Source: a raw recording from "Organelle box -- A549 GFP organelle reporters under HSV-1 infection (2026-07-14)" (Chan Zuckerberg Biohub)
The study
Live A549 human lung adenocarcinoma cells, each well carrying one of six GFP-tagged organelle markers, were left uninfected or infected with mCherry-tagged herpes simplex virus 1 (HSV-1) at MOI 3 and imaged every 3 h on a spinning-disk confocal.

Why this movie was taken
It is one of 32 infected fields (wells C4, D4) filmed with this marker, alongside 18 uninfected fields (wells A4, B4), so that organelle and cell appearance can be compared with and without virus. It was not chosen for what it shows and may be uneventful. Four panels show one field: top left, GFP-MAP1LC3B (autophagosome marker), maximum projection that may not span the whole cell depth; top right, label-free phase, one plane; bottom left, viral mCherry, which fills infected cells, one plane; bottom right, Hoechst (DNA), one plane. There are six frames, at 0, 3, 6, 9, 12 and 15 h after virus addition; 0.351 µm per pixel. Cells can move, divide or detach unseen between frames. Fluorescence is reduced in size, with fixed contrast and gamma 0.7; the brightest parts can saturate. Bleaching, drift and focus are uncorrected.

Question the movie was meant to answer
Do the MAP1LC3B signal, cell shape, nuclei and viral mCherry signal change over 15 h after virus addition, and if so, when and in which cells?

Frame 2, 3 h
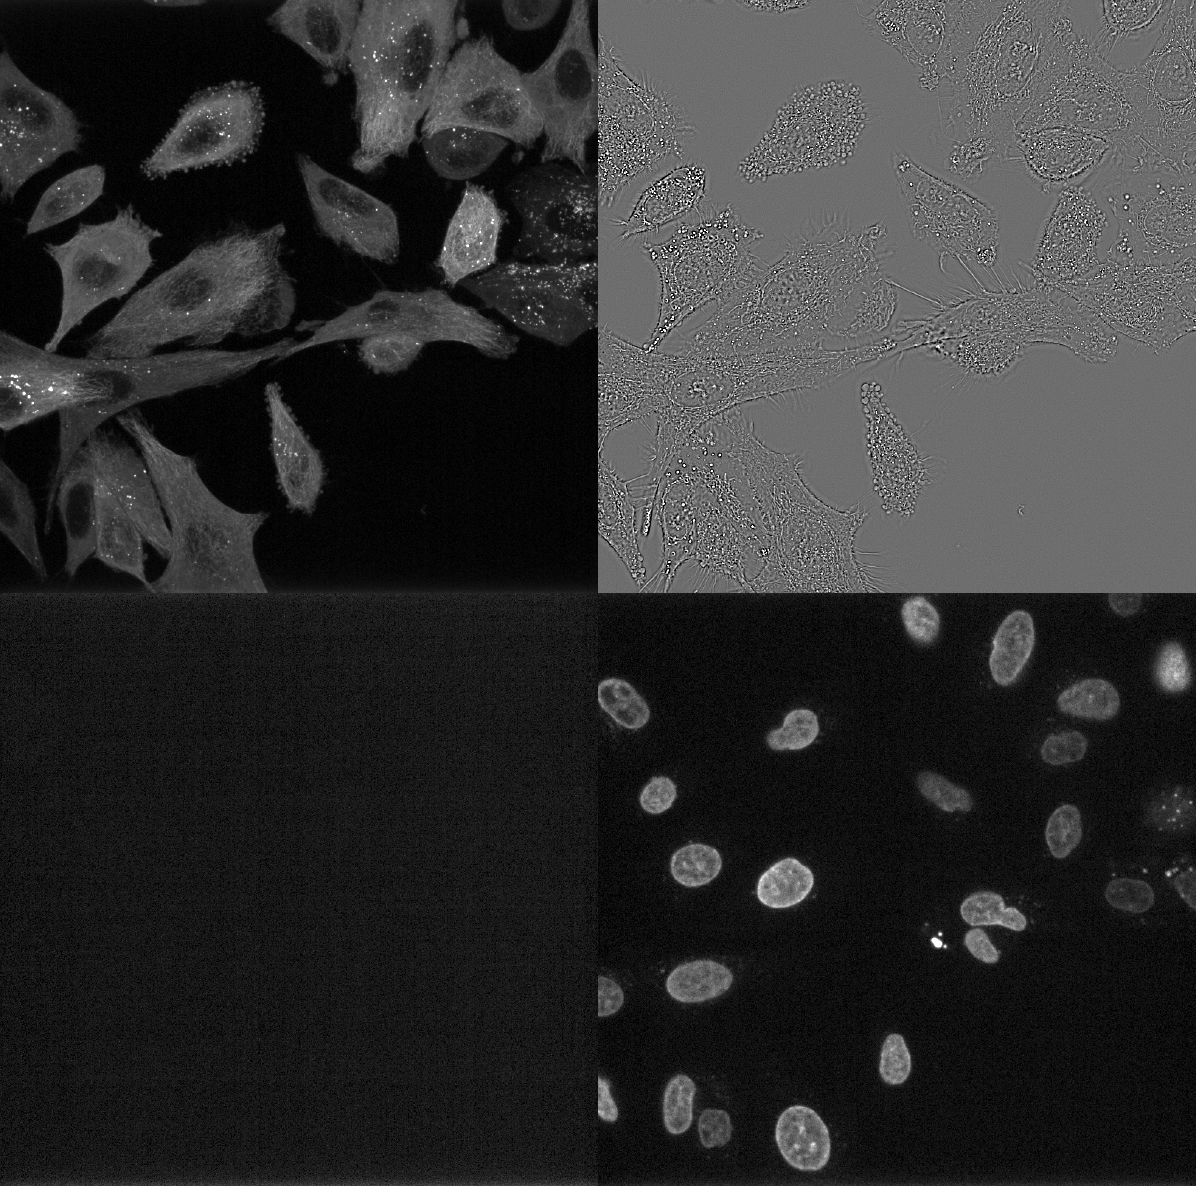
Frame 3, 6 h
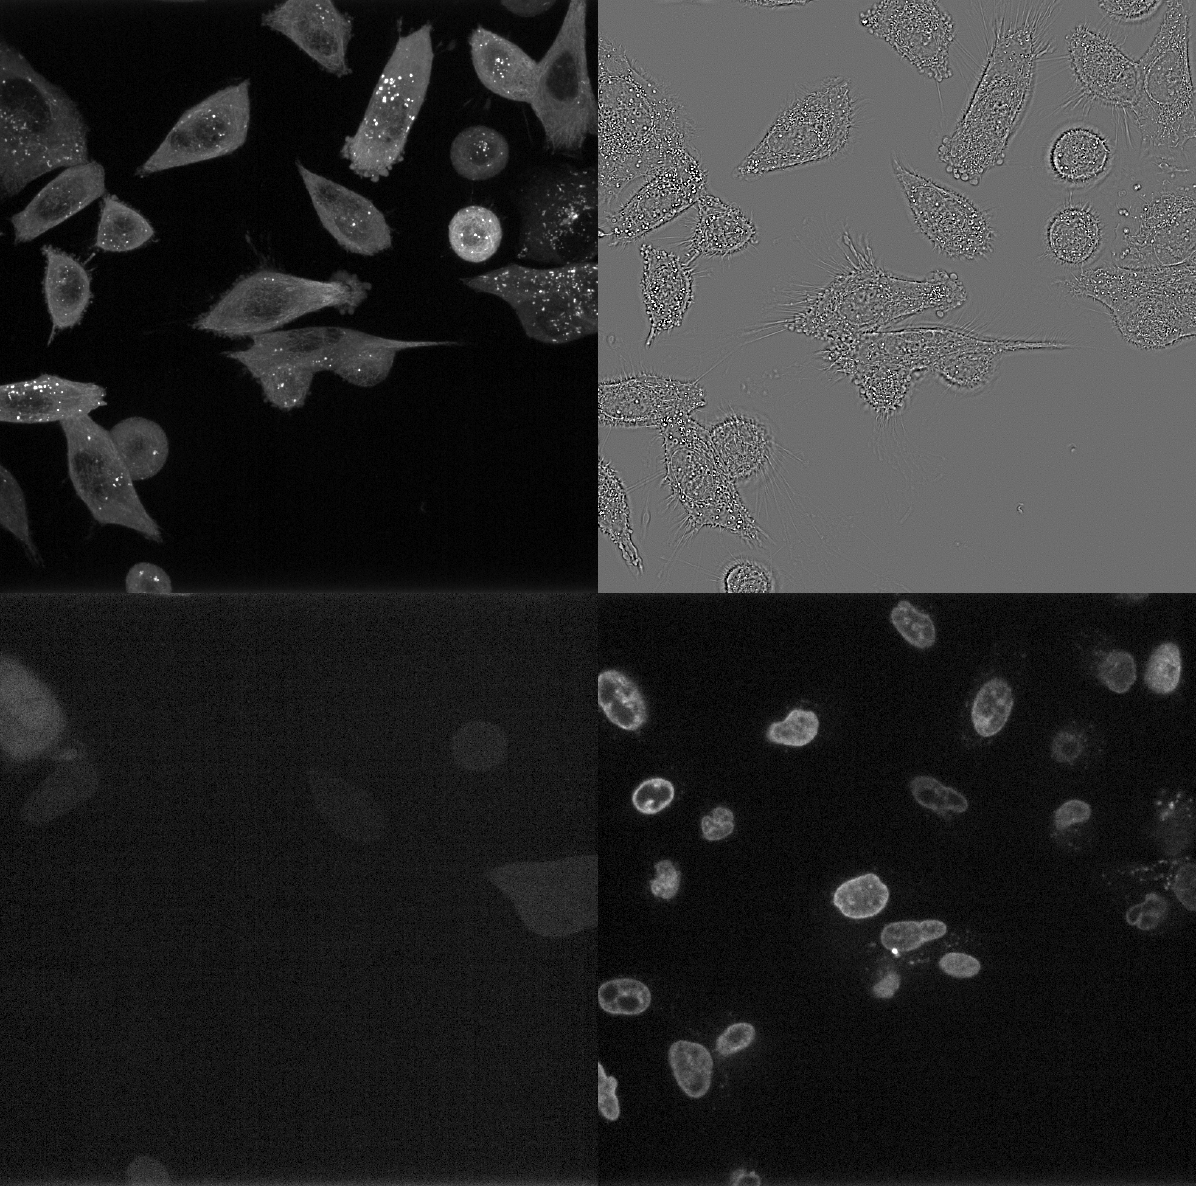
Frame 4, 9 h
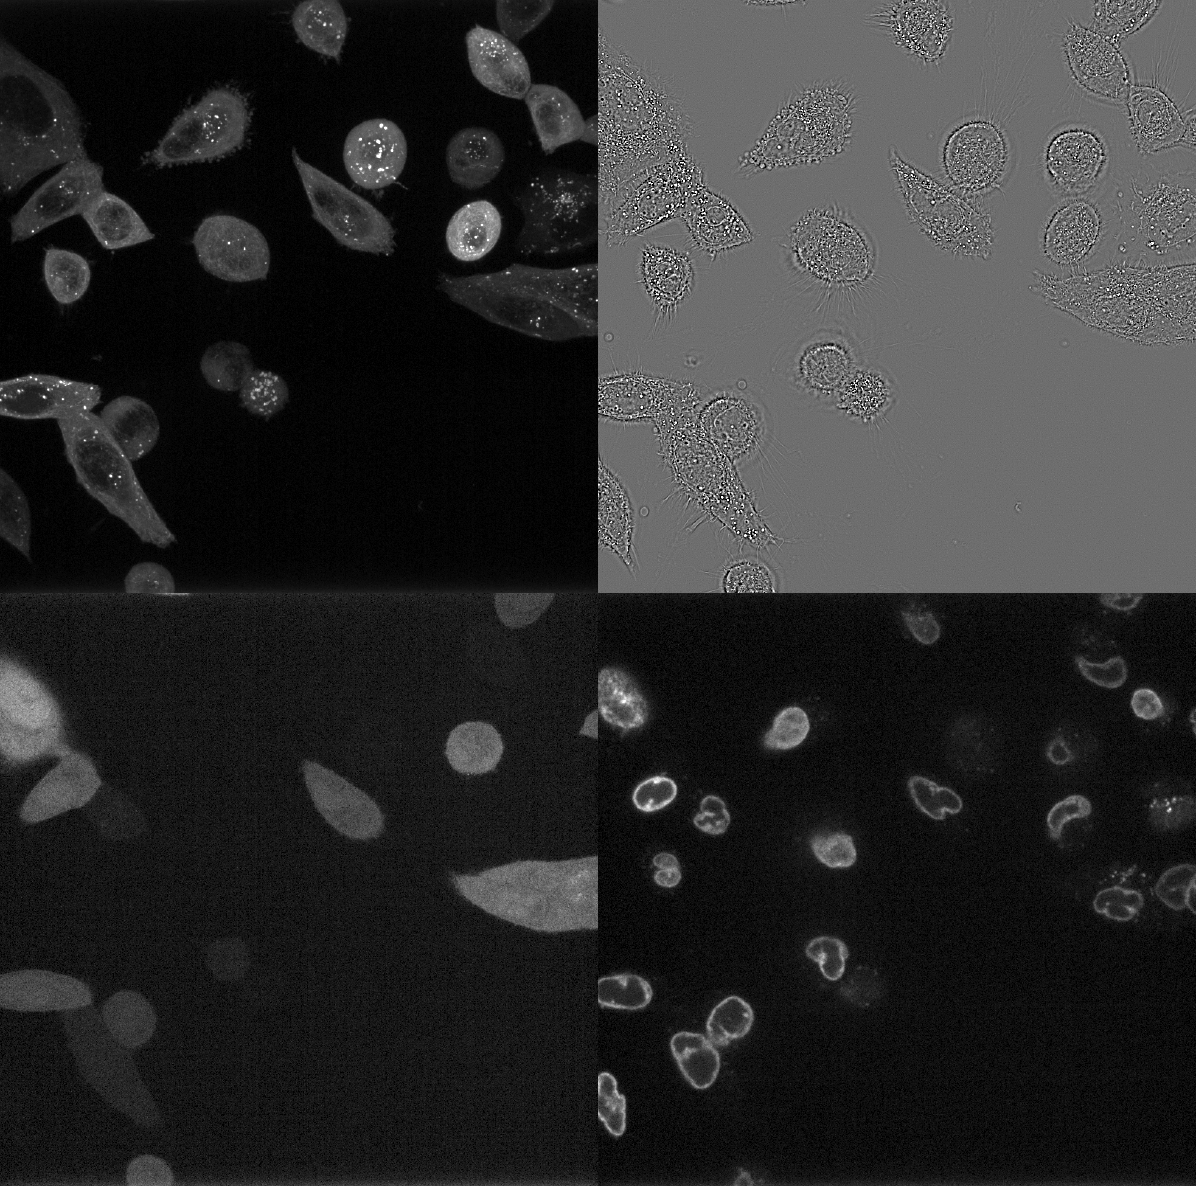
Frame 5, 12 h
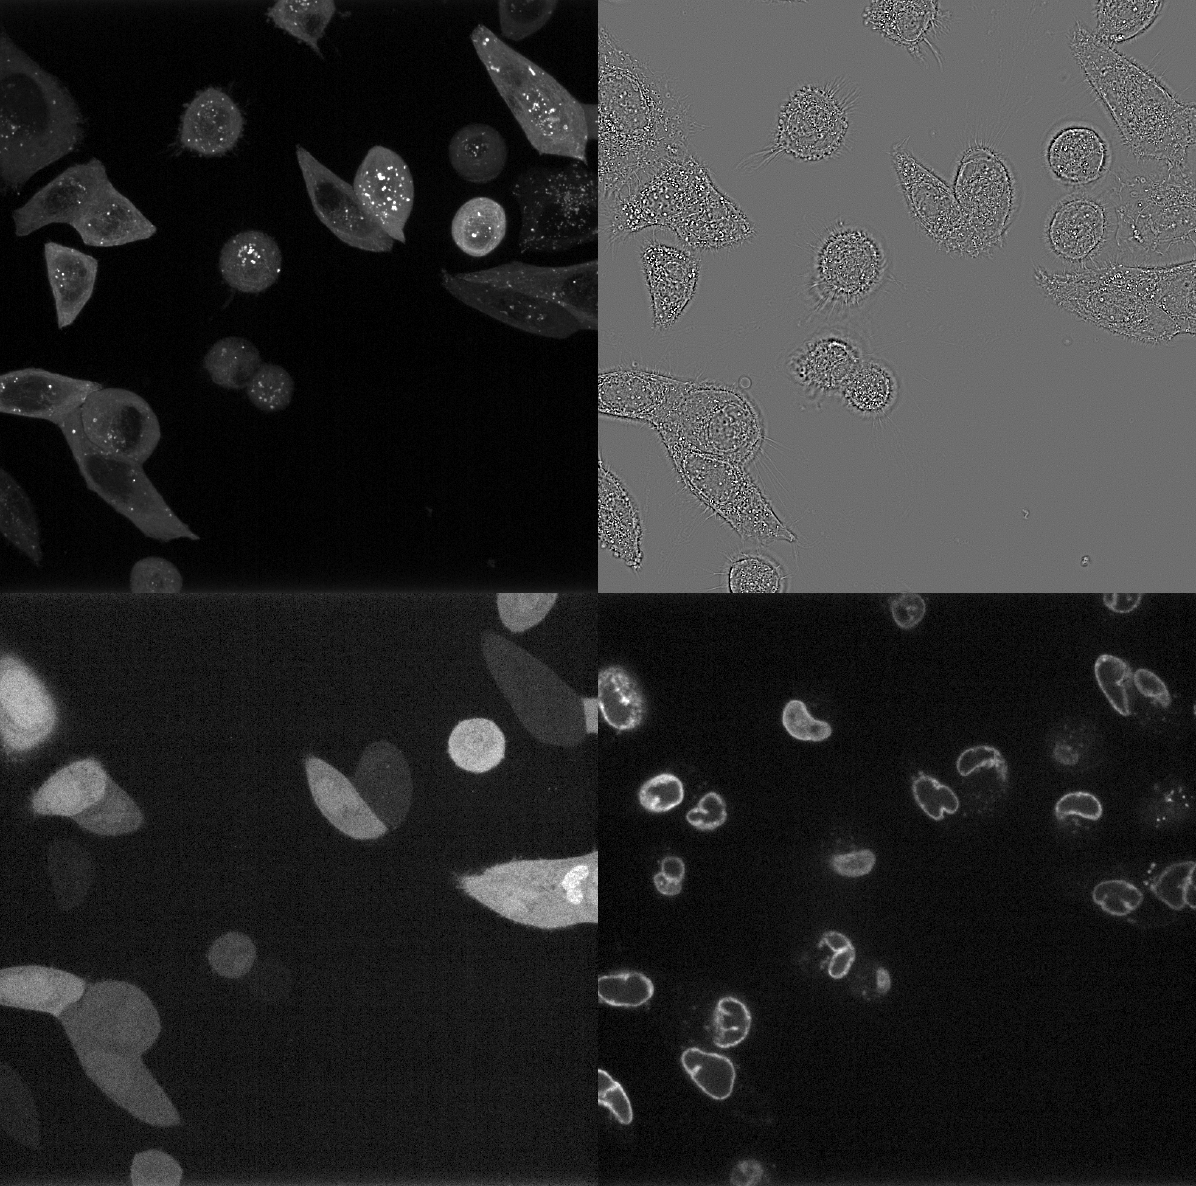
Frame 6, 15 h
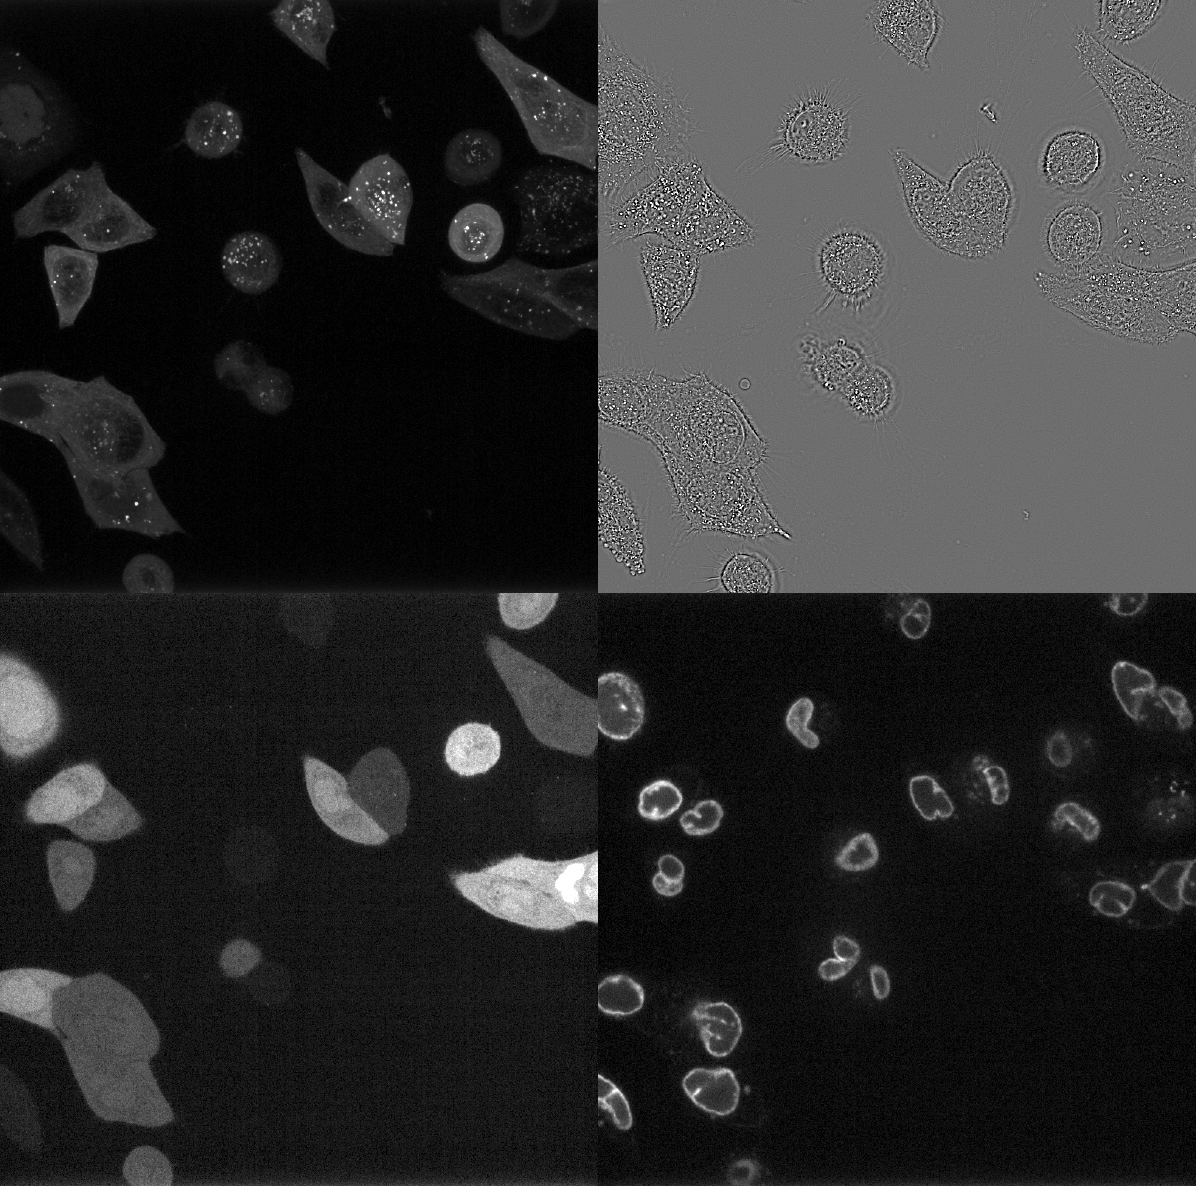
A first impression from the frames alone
Late reversal of MAP1LC3B compartmentation: one infected nucleus fills with GFP while its cytoplasm dims. Seen: through 12 h this early, strongly mCherry-positive cell has a nucleus darker than its cytoplasm in GFP-MAP1LC3B. At 15 h the nucleus is filled with signal, the cytoplasm is dimmer, and Hoechst has cleared to a rim around one large dark compartment. mCherry was already strong over this nucleus before the change, so simple bleed-through does not explain the timing. Known from the work cited in the notes: GFP-LC3 stayed out of HSV-1-infected nuclei (PMC12294389). Inference: the nuclear envelope or nuclear export of LC3 may have failed late in infection, or LC3 is bound inside a mature replication compartment. Only one cell shows this, in one frame.

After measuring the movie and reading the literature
Late in infection, LC3 switches into the nucleus
In four herpesvirus-infected cells from two wells, a fluorescent autophagy protein previously dimmer in the nucleus than around it became brighter there within 3 hours as the surrounding cytoplasm dimmed, although most infected cells did not do this and the cause is untested.

First, what could not be tested: there is no envelope marker, inert GFP or z-stack here, so the cause is open. The observation itself holds and is wider than first reported.

In the left-edge cell of D4_11, GFP-MAP1LC3B was lower over the nucleus through 12 h. At 15 h the pattern was inverted: nuclear signal 24 to 73, cytoplasm 61 to 28. The new signal is a flat disc inside the Hoechst rim. A right-edge cell in C4_2, another well, went from a ratio of 0.36 to 1.76 in the same interval and was 2.44 three hours later. Re-checking with a border-aware search exposed two cells I had missed, a touching interior pair in C4_11. The upper switched between 9 and 12 h (0.72 to 2.20, then 3.26). The lower, with two nuclear profiles, switched in both between 12 and 15 h (0.63 and 0.63 to 1.66 and 2.56).

The count is therefore 4 cells in 3 of 4 infected fields, against about 100 segmented mCherry-positive nuclei in the final frames, and none found in two uninfected fields. My detectors missed cases, so this is not a rate. The C4_11 pair may have fused, so there are three clearly separate sites.

Could the maximum projection have produced it? Not easily. In the cytoplasm nearest the nucleus, mCherry rose or held in three cells while GFP fell. But mCherry is a single plane. In C4_2 the outer cytoplasm lost mCherry as well, so retraction contributes; one side of the lower C4_11 cell lost 11%; and the D4_11 mCherry ratio also shifted. Bleed-through is excluded by brighter-mCherry nuclei with little GFP.

Two causes stay close. HSV-1 dilates nuclear pores and may breach the envelope at these times in Vero cells (PMC6584977), but a leak alone should stop at equality. EGFP-LC3 normally settles about 1.8-fold nuclear in uninfected COS-7 and HeLa cells and exchanges slowly (PMC2843706), so release from cytoplasmic complexes would also fit. That paper found no effect of blocking CRM1, which weakens the first reader's failed-export idea. Both profiles of the lower C4_11 cell switching together hints at a cell-wide trigger.

The nearest report keeps GFP-LC3 out of infected nuclei, but at 6 h (PMC12294389). What is left as new is the late, abrupt switch in a minority of living cells. The decisive next step is the archive's GFP z-stacks in the remaining infected fields, then another cytoplasmic GFP marker from the same experiment.

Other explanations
1) Release from cytoplasmic tethers or complexes, then slow entry and nuclear binding with an intact envelope, about 35%. FOR: normal EGFP-LC3 N/C is about 1.8 without CRM1 export (PMC2843706); both nuclear profiles of cell 4 together; ICP0 can dismantle microtubules (PMC2882321, abstract only). AGAINST: nothing here measures tethering; the switch is fast. 2) Projection, thickness or an overlying cell, about 7%. FOR: maximum projection; retraction in cell 2; mCherry ratio change in cell 1. AGAINST: mCherry in the cytoplasm nearest the nucleus rose or held in cells 1-3 while GFP fell; sharp nuclear outlines; two cases are interior. 3) Selective viral import or binding in replication compartments, about 5%. AGAINST: chromatin-poor compartments existed while GFP was still low there. 4) Cleavage releasing free GFP, about 5%. AGAINST: free EGFP is equal across the envelope (PMC2843706). 5) mCherry bleed-through, under 2%: nuclei with mCherry 652-672 have GFP 26-32. Remainder: unknown.

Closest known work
Nearest: PMC12294389 (passages opened). Same virus and protein; GFP-LC3 not seen in HSV-1-infected nuclei and antibody staining judged non-specific. Differs: fixed HOG cells at 6 hpi, before the 9-15 h switches here. PMC2843706 (passages opened): EGFP-LC3 about 1.8-fold nuclear in uninfected cells, slow exchange, CRM1-independent. Differs: steady state, no virus, no switch. PMC6584977 (passages opened): HSV-1 pore dilation and possible envelope breakdown. Differs: no LC3 or cytosolic reporter. PMC13622259 (abstract only): nuclear LC3 interactome and translocation in trabecular meshwork cells, no virus. Left as new: the abrupt late relocalisation of GFP-LC3 in some living HSV-1-infected cells. Nuclear GFP-LC3 itself and late envelope damage are already known.

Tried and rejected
Bleed-through: across 78 nuclear measurements with mCherry >200, nuclear GFP against mCherry r = -0.11. Field-wide intensity or focus change: neighbours do not invert. Edge artefact: two cells are interior. Withdrawn from my first version: 'none in C4_11'; 'cytoplasmic mCherry did not fall' as a general statement; '6-9 h after mCherry onset' (first mCherry to switch varies between cells within roughly 3-9 h). Higher median N/C in infected cells (0.68) than controls (0.39) is not used, because rounding in a maximum projection raises it. Other high-ratio infected nuclei, viewed in checks, were rounded, punctate, overlapping or indistinct, and were not counted.

